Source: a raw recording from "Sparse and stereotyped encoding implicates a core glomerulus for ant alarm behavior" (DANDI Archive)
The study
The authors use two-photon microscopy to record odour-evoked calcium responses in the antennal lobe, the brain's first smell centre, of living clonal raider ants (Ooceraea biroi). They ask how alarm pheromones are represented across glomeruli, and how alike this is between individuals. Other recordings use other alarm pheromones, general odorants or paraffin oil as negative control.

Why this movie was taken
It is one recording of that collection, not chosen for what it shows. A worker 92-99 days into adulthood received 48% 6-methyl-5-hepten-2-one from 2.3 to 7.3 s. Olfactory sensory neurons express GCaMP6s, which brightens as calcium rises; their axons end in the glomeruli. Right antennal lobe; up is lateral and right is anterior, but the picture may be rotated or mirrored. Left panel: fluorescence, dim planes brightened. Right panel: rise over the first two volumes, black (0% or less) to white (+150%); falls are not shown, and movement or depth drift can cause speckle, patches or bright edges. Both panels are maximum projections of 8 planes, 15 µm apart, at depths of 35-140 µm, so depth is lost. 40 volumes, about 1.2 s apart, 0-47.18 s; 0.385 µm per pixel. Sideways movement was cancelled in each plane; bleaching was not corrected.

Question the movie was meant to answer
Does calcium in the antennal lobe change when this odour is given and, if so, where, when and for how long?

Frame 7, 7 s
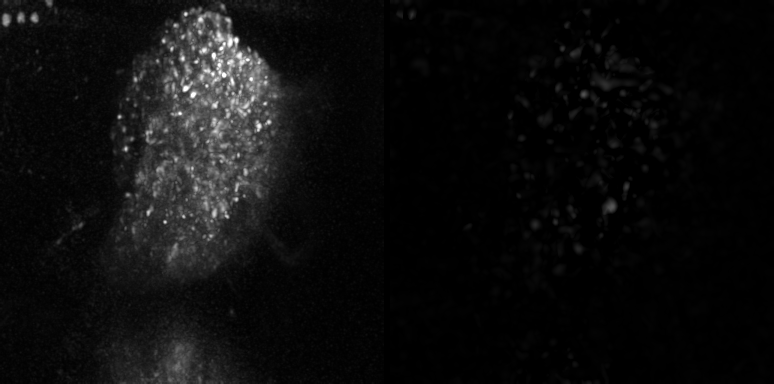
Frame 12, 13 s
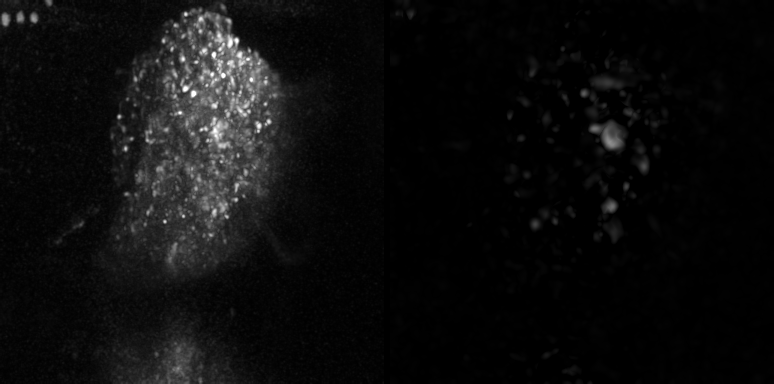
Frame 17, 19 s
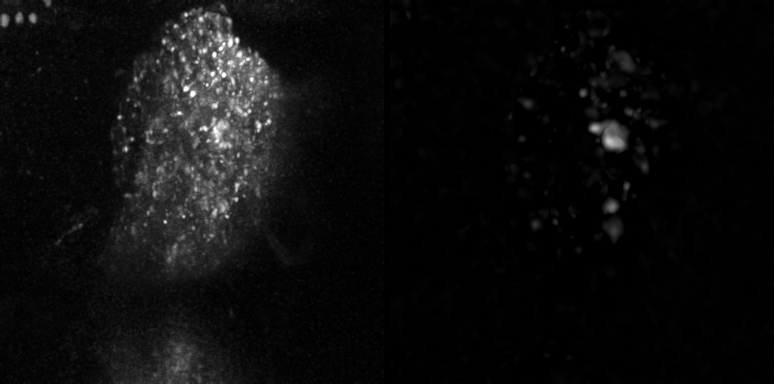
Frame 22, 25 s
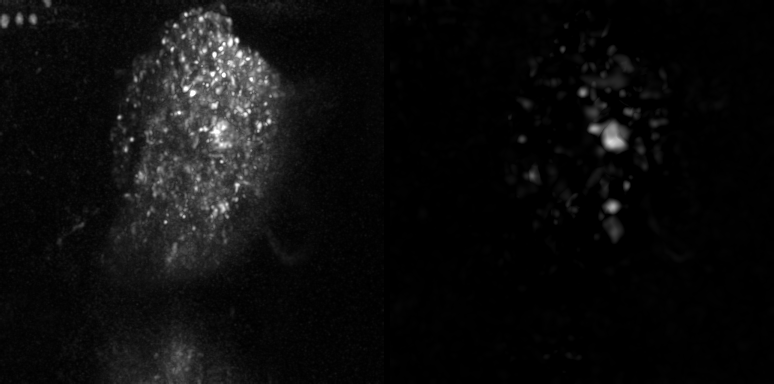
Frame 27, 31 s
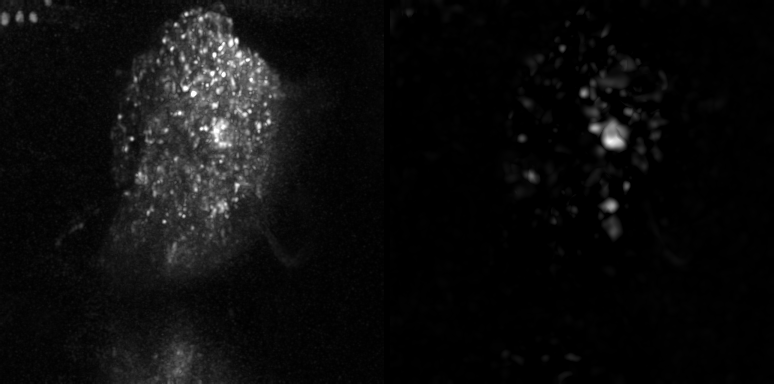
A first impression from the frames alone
Sensory terminals ramp up after the 5 s pulse ends and stay high for about 40 s without clear recovery. Frames: the rise is faint at 6-7 s, clear at 8 s, still growing at 13, 19, 25 and 31 s, and still about 95% above rest at 47 s, although the valve closed at 7.3 s. It survives the 38-39 s return of the tissue towards its starting depth, which removes most other rises, so drift alone is a poor explanation. Known: GCaMP6s signal falls within seconds once calcium falls, and bleaching can only lower the signal. Inference: calcium entry continues, through lingering odour, slow receptor shut-off, prolonged firing or slow presynaptic calcium clearance. The earlier notes report the same persistence in a repeat in this ant, while glomeruli driven by 4-methyl-3-hexanol largely recover. If it is neural, a brief alarm cue would leave a lasting trace already in the sensory axons.

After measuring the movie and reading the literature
Ant smell input stays active after brief odour
In three of four recordings of one alarm odour given for 5 seconds, a spot in the ant's smell centre brightened and kept at least four-fifths of its peak brightening until recording stopped about 40 seconds later; in the fourth it mostly faded, and why it lasts is untested.

What could not be tested comes first: there was no odour trace, paraffin-oil trial, single-plane data, trial order or spike recording. The cause of the effect is therefore open.

What is seen is firm in this movie. After a five-second pulse of 6-methyl-5-hepten-2-one, the sensory axons at one central site of the antennal lobe brighten from 7.3 s, climb slowly and stand about 80% above rest at 47 s. A fixed disc keeps 79% of its peak and the core 89%. The raw picture agrees while the rest of the lobe fades by a quarter. The tissue drifts in depth and partly returns near 38 s; several other rises vanish then and this one stays, although it steps up at that moment, so late growth is less secure than persistence.

The first reader's timing needs correcting. In 6 of 6 movies, with three odours, the strongest responses start at 7.3-8.5 s. The odour probably arrives about 5 s after the valve, and the true pulse may end near 12 s (inference). That leaves about 35 s of excess.

Repetition is good but not complete. In the four movies of this odour the disc keeps 79, 89, 82 and 23% of its peak; two of the three lasting cases are the same ant. The exception, rec_16001175, also rises as fast as an alcohol response. In 0 of 2 alcohol movies does the strongest peak last, though a weaker patch in each keeps about half. Within the same-ant repeat, two other patches recover while the core holds, but the patch's own lower edge falls to half.

In this ant's 4-methyl-3-hexanol movie, the matching place starts bright and declines with a time constant of about 20 s to near its resting contrast. The rise panel cannot show this. The bright state is thus reversible; whether it was left from an earlier trial, suppressed by the alcohol or spontaneous is unknown.

Both panels are maximum projections. They could merge two glomeruli and favour lasting rises, but would not by themselves double the raw brightness at one site.

I favour prolonged calcium entry (about 55%) over lingering odour acting on a sensitive receptor (about 30%). A memory-like trace for alarm is untested.

The nearest paper opened, PMC11265976, already reports slower decline of 3-hexanone responses in one glomerulus of old ants, and PMC5960692 reports prolonged receptor-axon calcium in flies. What remains is a new case: this odour, one site, 3 of 4 movies. The source paper could not be opened and may plot it.

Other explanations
1. Lingering odour at the antenna or in the tubing, read by a sensitive receptor (about 30%). For: 48% source, about 5 s delivery delay, variable recovery between movies (3 of 4 lasting). Against: other patches recover in the repeat trial, but they could simply need more odour, so this is not excluded.
2. Slow calcium clearance or indicator behaviour at this site (about 8%). For: about 20 s time constant in the hexanol movie. Against: the signal keeps climbing for more than 10 s after the alcohol responses have peaked.
3. Spontaneous long events (about 4%). For: in rec_16001175 one patch (156,156) starts at 27.8 s; this ant's patch is bright before odour in the hexanol movie. Against: start at 7.3-8.5 s in 4 of 4 movies of this odour.
4. Depth drift, projection or bleaching as the whole cause (about 3%). For: texture similarity falls to 0.72 in the main movie and to 0.61 in the repeat, which never returns towards its start, so only the main movie offers the return test. Against: rec_15993354 shows the effect with similarity 0.82 or more; bleaching only lowers the signal.

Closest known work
Nearest opened: PMC11265976 (in parts). Same laboratory, species, indicator and 5 s stimulus; 3-hexanone responses in PGb 'declined more slowly in old versus young ants', so odour- and glomerulus-specific slow decay in this ant is already printed. Differs: another ketone, slow decline rather than near-plateau; 6-methyl-5-hepten-2-one is not in its imaging panel. Whether the patch here is PGb was not tested.
PMC5960692 (opened in parts): fly receptor-axon calcium responses outlasting 10 s odours, classed 'prolonged'. Same: prolonged axonal calcium. Differs: fly, other odours, interest in several seconds.
Montague, Mathew and Carlson 2011, titled 'Similar odorants elicit different behavioral and physiological responses, some supersustained' (not opened; seen only in the reference list of PMC11449909): by title the nearest phenomenon.
PMC13733831 (abstract only): spontaneous calcium events in pupal ant sensory neurons. PMC9941220 (opened): no match for the odour's name in that spelling.
PMC3499765 (opened): searched words not found.
Left as possibly new: this odour, at this site, lasting about 35-40 s in 3 of 4 movies.

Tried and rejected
Lobe-wide brightening: rejected, the lobe dims. Depth drift: rejected for persistence in the main movie, accepted for the late step and for several small patches; weaker control in the repeat, whose texture similarity only falls (0.61 at the end). Clipping and repeated frames: rejected. A neural delay in onset: not supported, 6 of 6 movies start alike. Permanent indicator lock-up: disfavoured by the hexanol movie.
Projection and selection: the right panel takes the largest rise of 8 planes and hides falls, so it can favour lasting rises and can merge glomeruli at different depths; the a check outline was drawn from late frames, which favours lasting pixels. The left panel (also a maximum projection, with dim planes brightened) and a fixed 9 px disc still show persistence, at 79% rather than 89%. 'One glomerulus' remains inferred, as the core and lower edge differ in the repeat.
Positive control: the same measure finds half-decays of 7-18 s in 6 of 6 hexanol peaks. First registration script printed nothing, redone; matches were modest (0.29-0.46 for the repeat, 0.48-0.65 for hexanol). Searches ran out before the supersustained literature could be opened.

